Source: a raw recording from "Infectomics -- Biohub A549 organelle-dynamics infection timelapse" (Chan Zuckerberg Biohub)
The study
The archive films live A549 human lung adenocarcinoma cells carrying fluorescent reporters, in 3D over time on a combined label-free and light-sheet microscope, to follow organelles with and without flavivirus infection. With this marker there are 30 Zika fields (five wells) and 6 uninfected fields (one well).

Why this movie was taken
It is one field of many, from well B2, Zika virus at MOI 5; it was not chosen for what it shows. Left panel: fluorescence, green = TOMM20 (mitochondria), magenta = pAL17 (viral infection reporter). From general knowledge, not the record, such sensors are anchored in the endoplasmic reticulum and move into the nucleus once cut by the viral protease. Right panel: label-free phase of the same field, one plane. 61 frames, 30 min apart, from 5 h to 35 h after infection (taking the archive's 'hours post perturbation' as the first frame); 0.227 µm per pixel. Fluorescence is a projection that may miss part of the cells' depth, shown with gamma 0.7 and fixed contrast; the brightest parts can saturate. Bleaching, drift and focus are uncorrected. Fields of one well can overlap.

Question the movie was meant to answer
Do the mitochondria, the reporter's brightness and location, and the cells' shape and number change over this period, and if so, when and in which cells?

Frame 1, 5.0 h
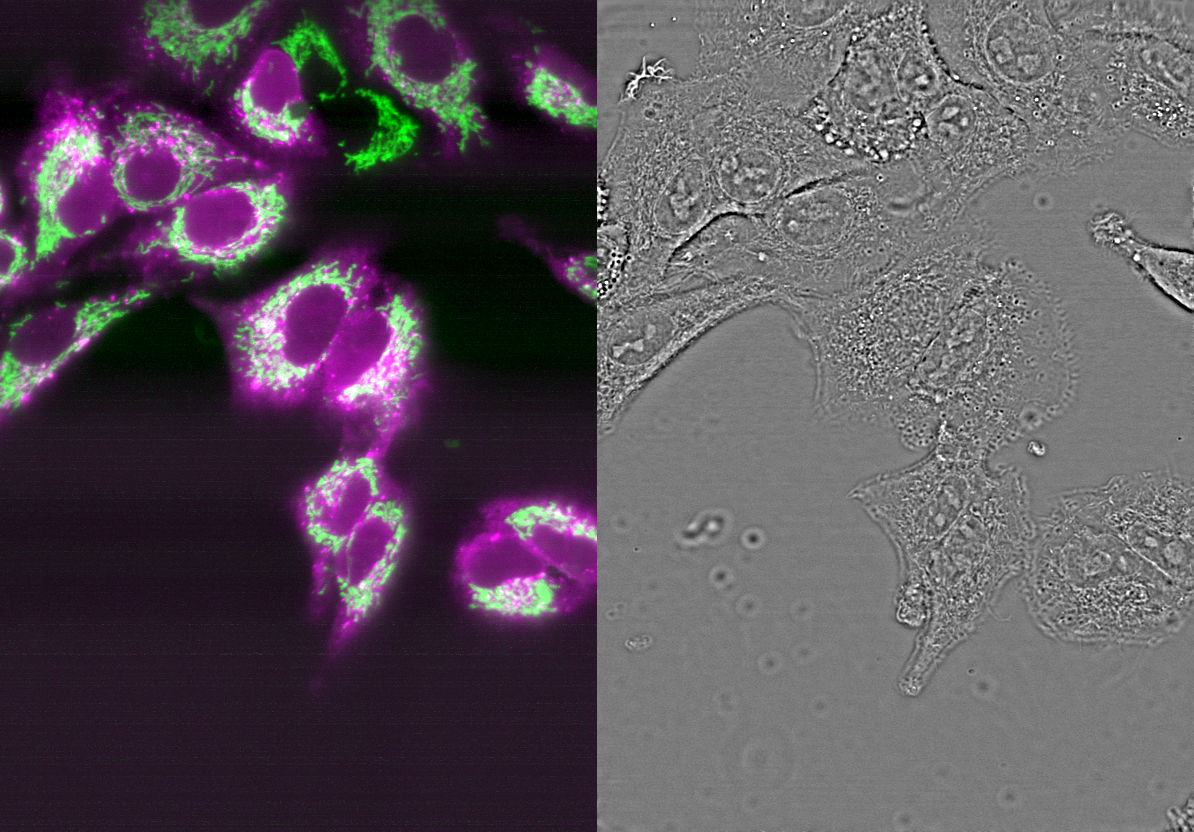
These are A549 lung epithelial cells. TOMM20, a receptor of the outer-membrane import complex, outlines their mitochondria, and the pAL17 reporter is there to sense infection. After entry, Zika's RNA genome is translated at the endoplasmic reticulum into a polyprotein that the viral NS2B-NS3 protease helps cut. If pAL17 works like similar sensors, that protease also frees its fluorescent part to enter the nucleus. The experiment asks when this happens in each cell, and whether mitochondria, cell shape and survival change with it.

At 5 h the cells look healthy. They are flat and spread, with clear nuclei and nucleoli in phase, and they form a loose sheet with open substrate below. Several sit as close pairs, probably recent daughters. Their mitochondria are mostly threads and short rods packed around the nucleus, longer and more separate in some cells than in others.

The reporter already fills many nuclei smoothly, and also lies in the cytoplasm and in perinuclear puncta. Substantial viral protease is unlikely this early, so the nuclear signal is probably baseline leakage or uncut probe, with some overlap from the projection; early cleavage cannot be excluded. Reporter level varies, and a few cells in the upper group have bright mitochondria but almost no reporter, so infection there could go unreported. Each cell must be judged against its own starting level.

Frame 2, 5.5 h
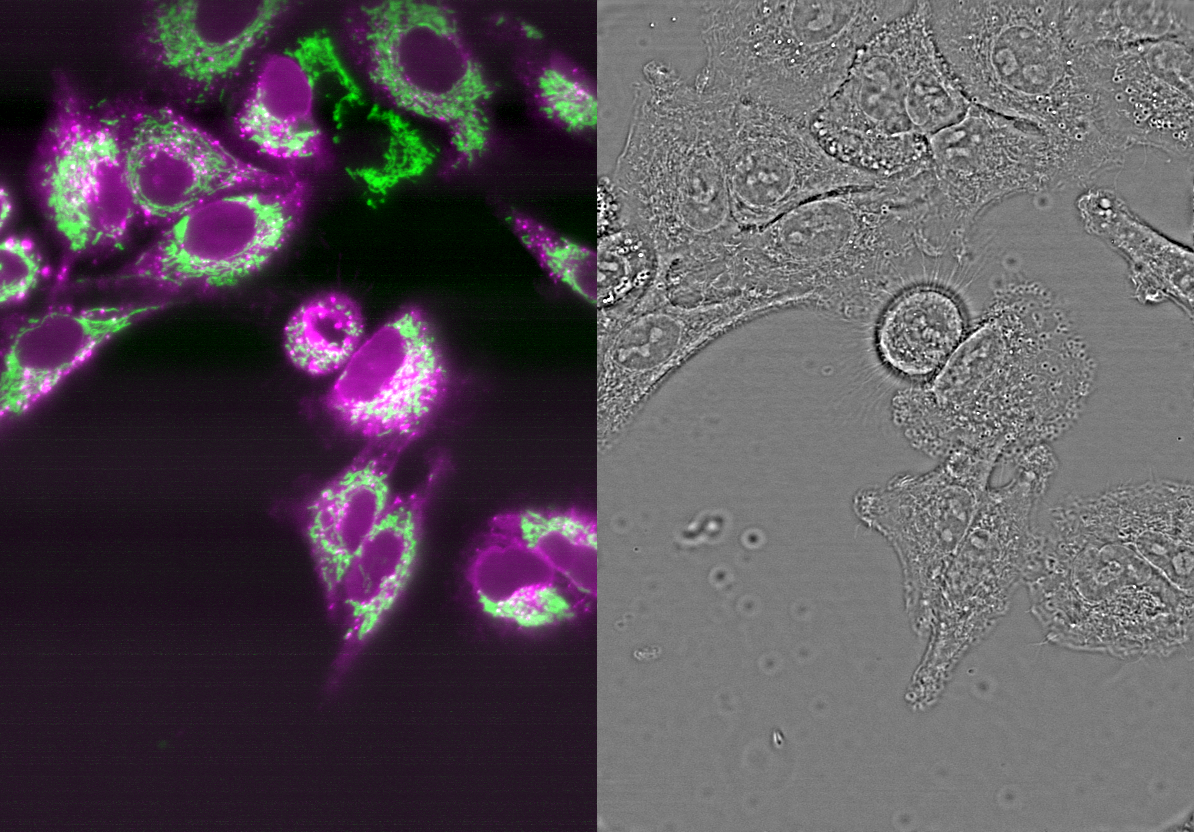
One cell of the central pair has probably entered mitosis. Within half an hour it has pulled in from a broad, flat spread to a smooth sphere, leaving fine fibres that still reach the substrate. Its nuclear outline is gone, and the reporter that filled the nucleus now lies around a dark, irregular centre. That fits nuclear envelope breakdown, with condensed chromosomes excluding the reporter. Its mitochondria have become short pieces scattered around this centre, as expected from mitotic fission, which helps share them between daughters. Early death is the main alternative, but the cell shows no blebs; a division would settle it.

This loss of nuclear reporter therefore reflects the cell cycle and says nothing about protease activity. Its partner stays flat, with an intact nucleus, so the earlier idea of recent daughters now looks unlikely for this pair.

The other cells shift and reshape modestly, keeping threadlike mitochondria and similar nuclear reporter, with no clear sign of infection yet.

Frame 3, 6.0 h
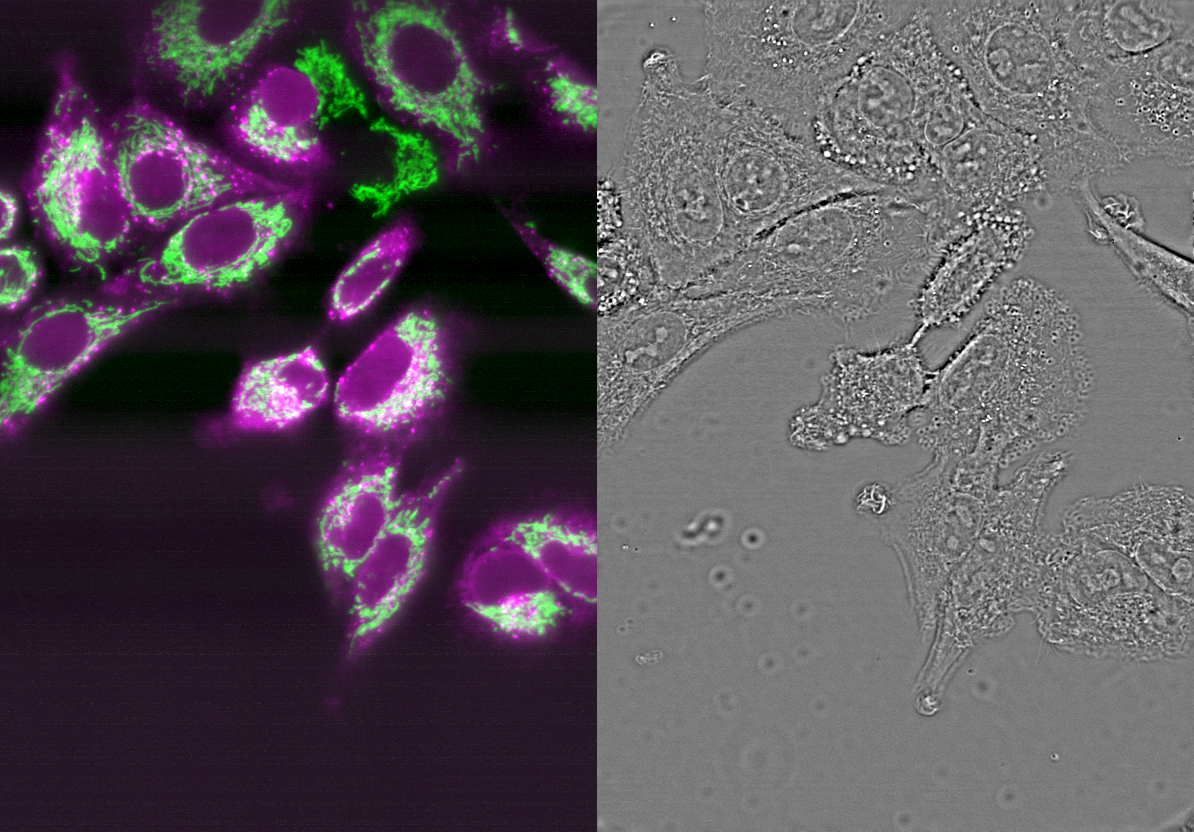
The rounded cell has divided, which confirms mitosis and rules out early death. Within half an hour it went from a sphere to two daughters that are already respreading, one elongated toward the upper sheet and one broader with a ruffled lobe. A thin strand still joins them, probably the intercellular bridge, so final abscission may not have happened. Both inherited mitochondria: a slim rim around the nucleus in the elongated daughter and a dense mass beside it in the other. That looks uneven, but their different shapes and the projection could exaggerate it.

Each daughter again has a nuclear region containing reporter, fairly smooth in the elongated one and patchier in the other. The reporter was probably re-imported as envelopes reformed, so some was likely already soluble; this does not show new protease cleavage.

Below, one cell of the lower pair has pulled back its side protrusion, leaving a small rounded body with faint reporter, probably a retraction remnant. Elsewhere, mitochondria and reporter are little changed, with no clear sign of infection.

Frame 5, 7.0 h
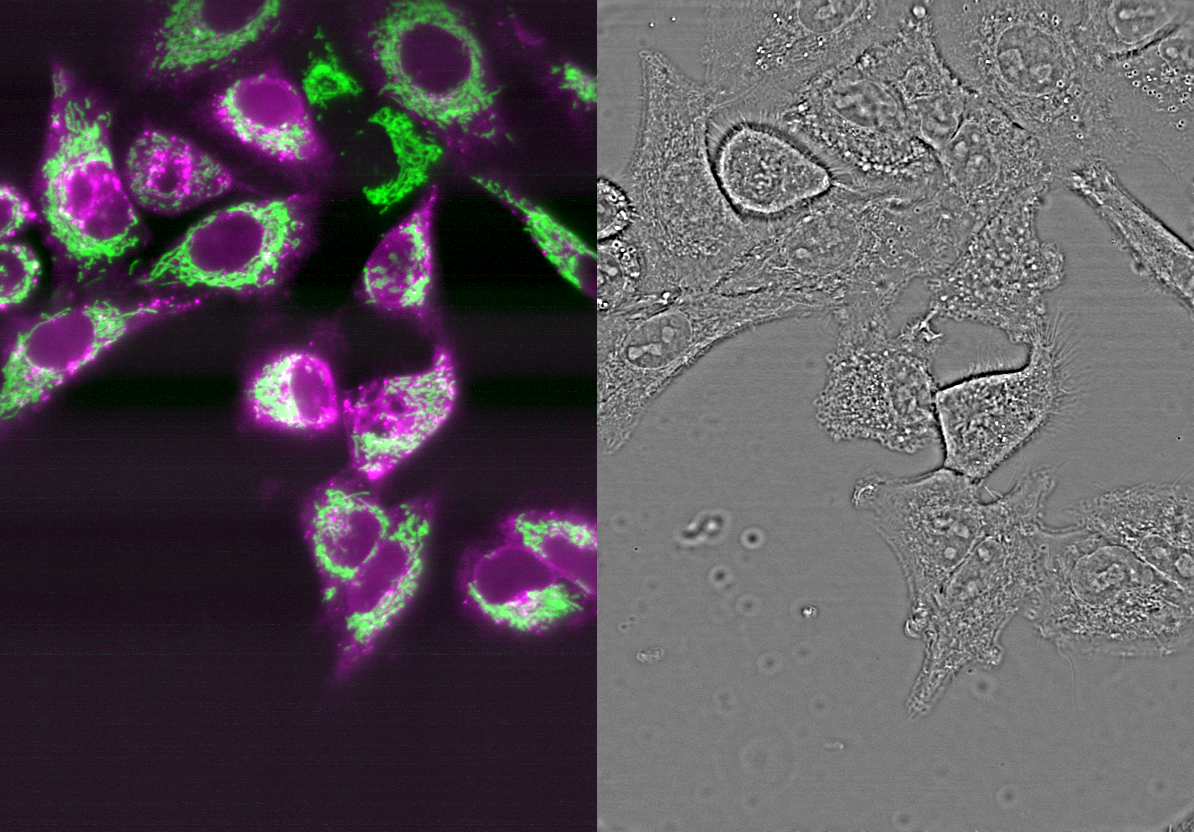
Two more cells have probably entered mitosis. The flat partner of the divided cell, whose nucleus was intact at 6.5 h, has since contracted, leaving fine retraction fibres on the substrate. Its reporter no longer fills a smooth nucleus but breaks up around dark patches, and its mitochondria lie scattered as short pieces, consistent with envelope breakdown around condensing chromosomes. One cell in the upper-left sheet has rounded too, with small mitochondrial fragments and bright reporter clumps around a dark centre. Division by each would confirm this. These cells still progress through the cycle at 7 h, so any infection has not yet blocked entry into mitosis.

The daughters have spread further and the strand between them is no longer continuous, suggesting the bridge has been severed. Nuclear reporter is smooth again in the lower daughter.

Beside the rounded sheet cell, a flat neighbour has gained bright reporter patches over its nucleus; early prophase, overlying endoplasmic reticulum or an infection response are all possible.

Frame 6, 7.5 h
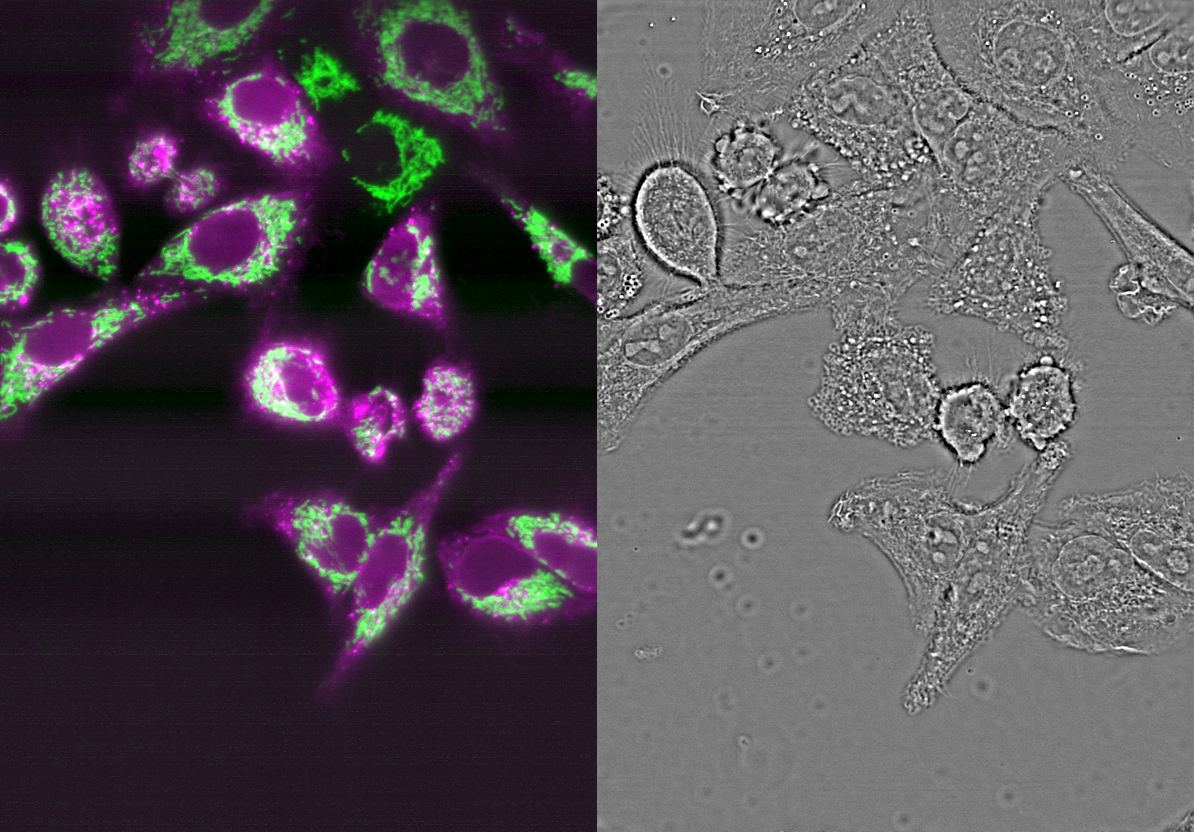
Both cells suspected of mitosis have divided, which confirms those calls. The sheet cell has split into two small, blebbing daughters, with a narrow waist still joining them and thin strands of mitochondria drawn through it, so cytokinesis is probably late but unfinished. The central cell has also become two rounded daughters. In both pairs each daughter inherits short mitochondrial pieces, and the reporter remains clumped or patchy, with no smooth nucleus yet. The blebs fit cortical contraction during cytokinesis rather than death, and respreading would support this.

The flat neighbour has now rounded into a teardrop with retraction fibres. It has lost its nuclear outline, and its mitochondria have gone from a perinuclear network to scattered fragments among reporter clumps. The patches at 7 h were therefore probably early mitosis, which weakens the infection explanation.

The non-dividing cells keep threadlike mitochondria and similar nuclear reporter. The striking changes so far follow the cell cycle, and infection remains undemonstrated.

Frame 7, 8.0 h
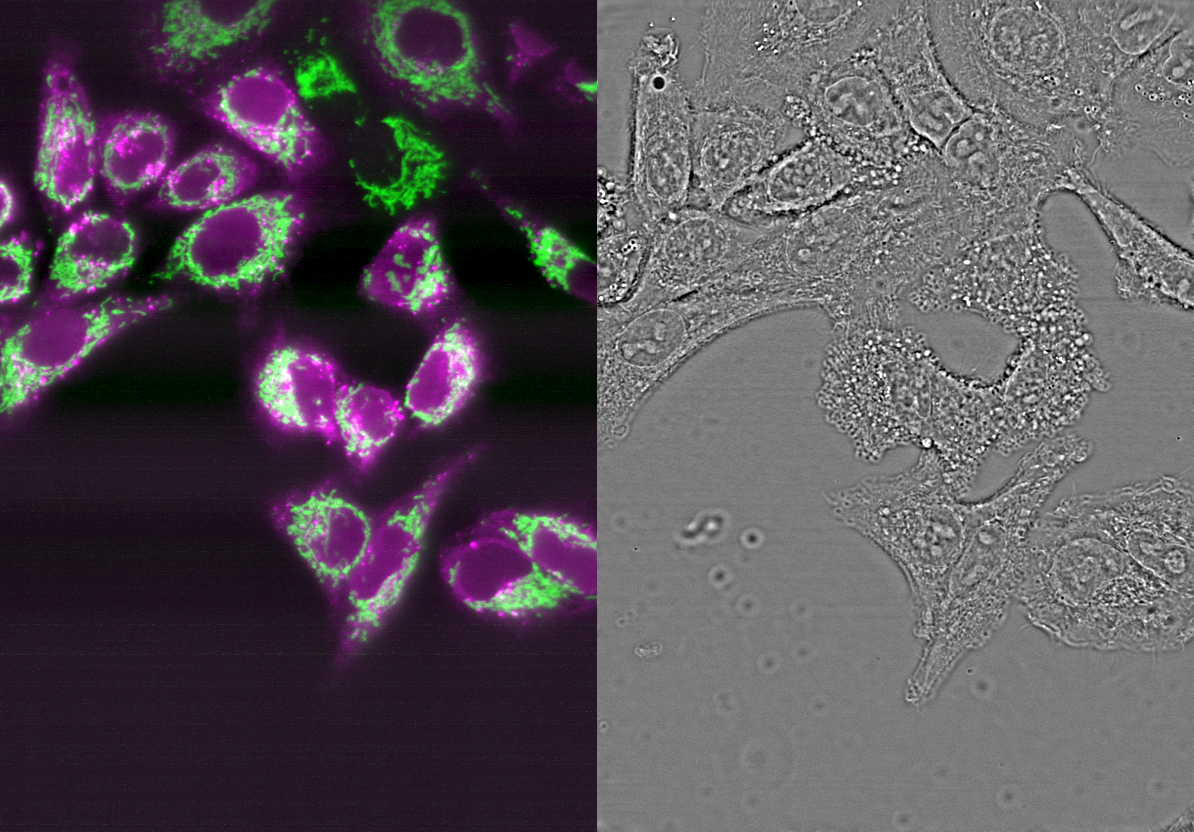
The teardrop cell has divided, confirming its mitosis and settling the 7 h reporter patches as a mitotic change. Its two daughters are already flattening. One is long and narrow, with a ruffled tip reaching along the direction of the mother's retraction fibres, which may have guided its respreading.

The two earlier pairs have also left mitosis. Their blebs are gone and they have flattened and rejoined their neighbours, which supports cytokinetic blebbing over death. The thin waist in the sheet pair is no longer visible, though a fine bridge could remain.

In these daughters the mitochondria have gone from scattered pieces to longer strands wrapped around the nucleus, probably through renewed fusion and transport along rebuilt microtubules. The reporter again fills recognisable nuclei, although some are dimmer than in non-dividing neighbours and bright clumps persist beside or over them. This fits reimport into reassembled nuclei rather than new cleavage.

Four divisions have now completed since 5 h. Non-dividing cells have changed little, so there is still no clear sign of infection.

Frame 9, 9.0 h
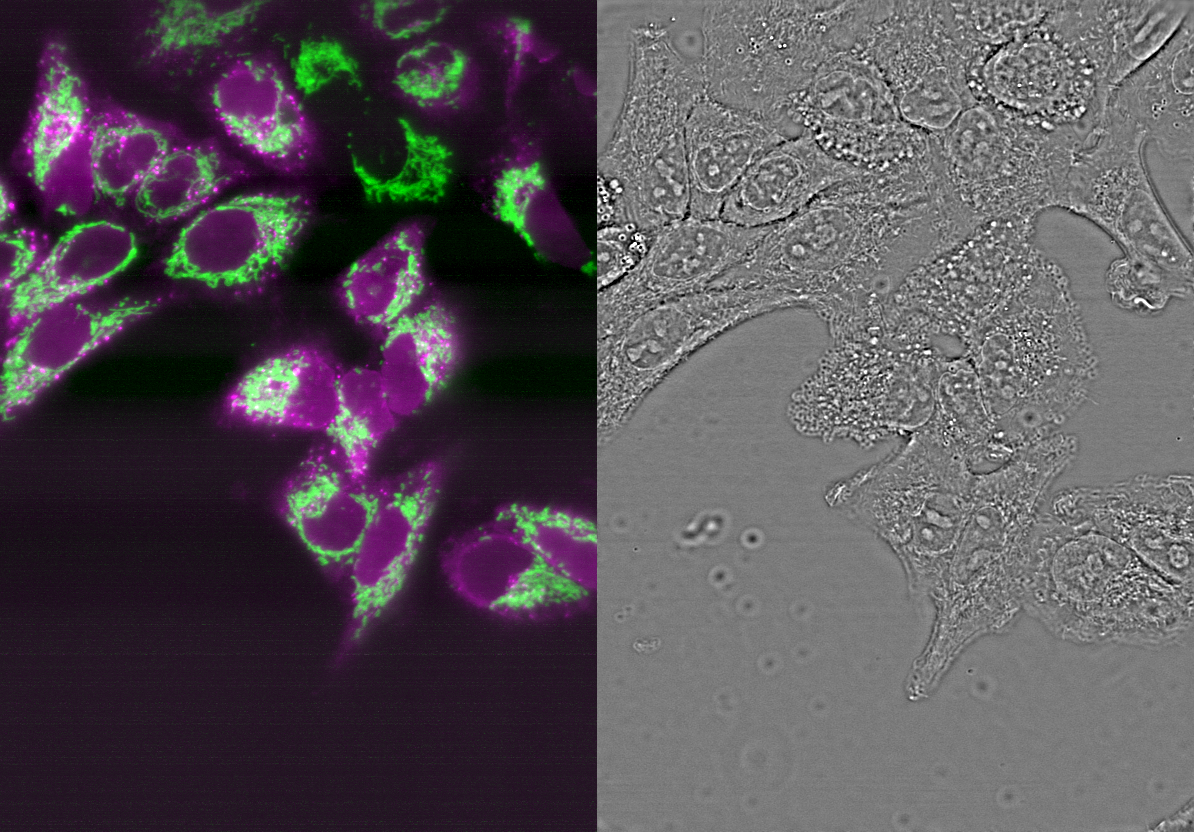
A fifth cell has rounded and probably divided. The broad, low-reporter cell near the upper edge of the sheet rounded into a sphere by 8.5 h, its mitochondria breaking from a spread perinuclear network into small scattered pieces. By 9 h two smaller bodies lie there, each with its own mitochondria; one is partly out of view. Cells therefore still complete mitosis at 9 h.

The central cells are meanwhile spreading and polarising. Their broad, thin margins have nearly closed the gap between them, as epithelial cells do when they re-establish contacts. In three of them the nuclei now sit close together while the mitochondria gather on the outer side, in one as a dense ring-shaped cluster. This probably reflects reorganised microtubules and centrosome position after respreading, though an early infection effect cannot be excluded.

Reporter is becoming smoother in these nuclei, consistent with recovery after mitosis. Flat cells nearby keep threadlike mitochondria and similar nuclear reporter, so protease activity remains undemonstrated.

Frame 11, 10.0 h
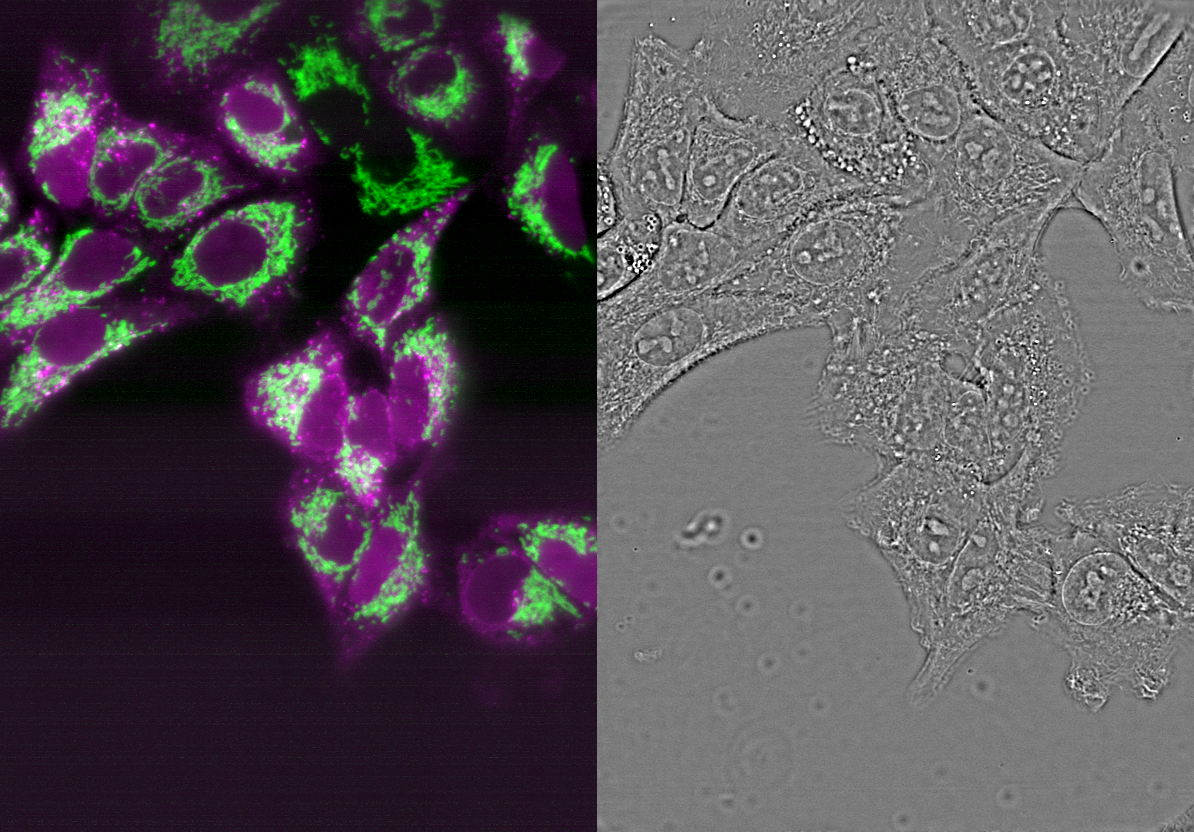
The cells are mostly in interphase now, using the hour to spread and rejoin the sheet, and one of them shows the first candidate sign of viral protease. In the right-hand cell of the lower central pair, which has not divided, nuclear reporter has climbed from about 0.8 of the level around its mitochondria at 5 h to about 1.4 times now. Post-mitotic import cannot explain this; release from ER membranes can, although nuclear shape or expression could contribute. The timing is plausible, because a similar Zika sensor in A549 cells first entered nuclei at 8 to 9.5 h and stayed out in mock infection (PMC5850402).

The uppermost central daughter has stretched into a spindle whose tip reaches the low-reporter cells above. In the left central daughter, the dense mitochondrial ring has loosened into a broader cluster, which favours recovery of its microtubule layout after mitosis. The three neighbouring nuclei still sit together with mitochondria outward, so the polarity persists.

Near the upper edge, the probable fifth division is better supported: two flattened cells now have clear nuclei with mitochondria around them. The lower-right pair has pushed ruffled lobes onto open substrate, consistent with actin-driven protrusion.

In other cells nuclear reporter shows only post-mitotic recovery, mitochondria remain threadlike in many, and no cell is obviously dying.

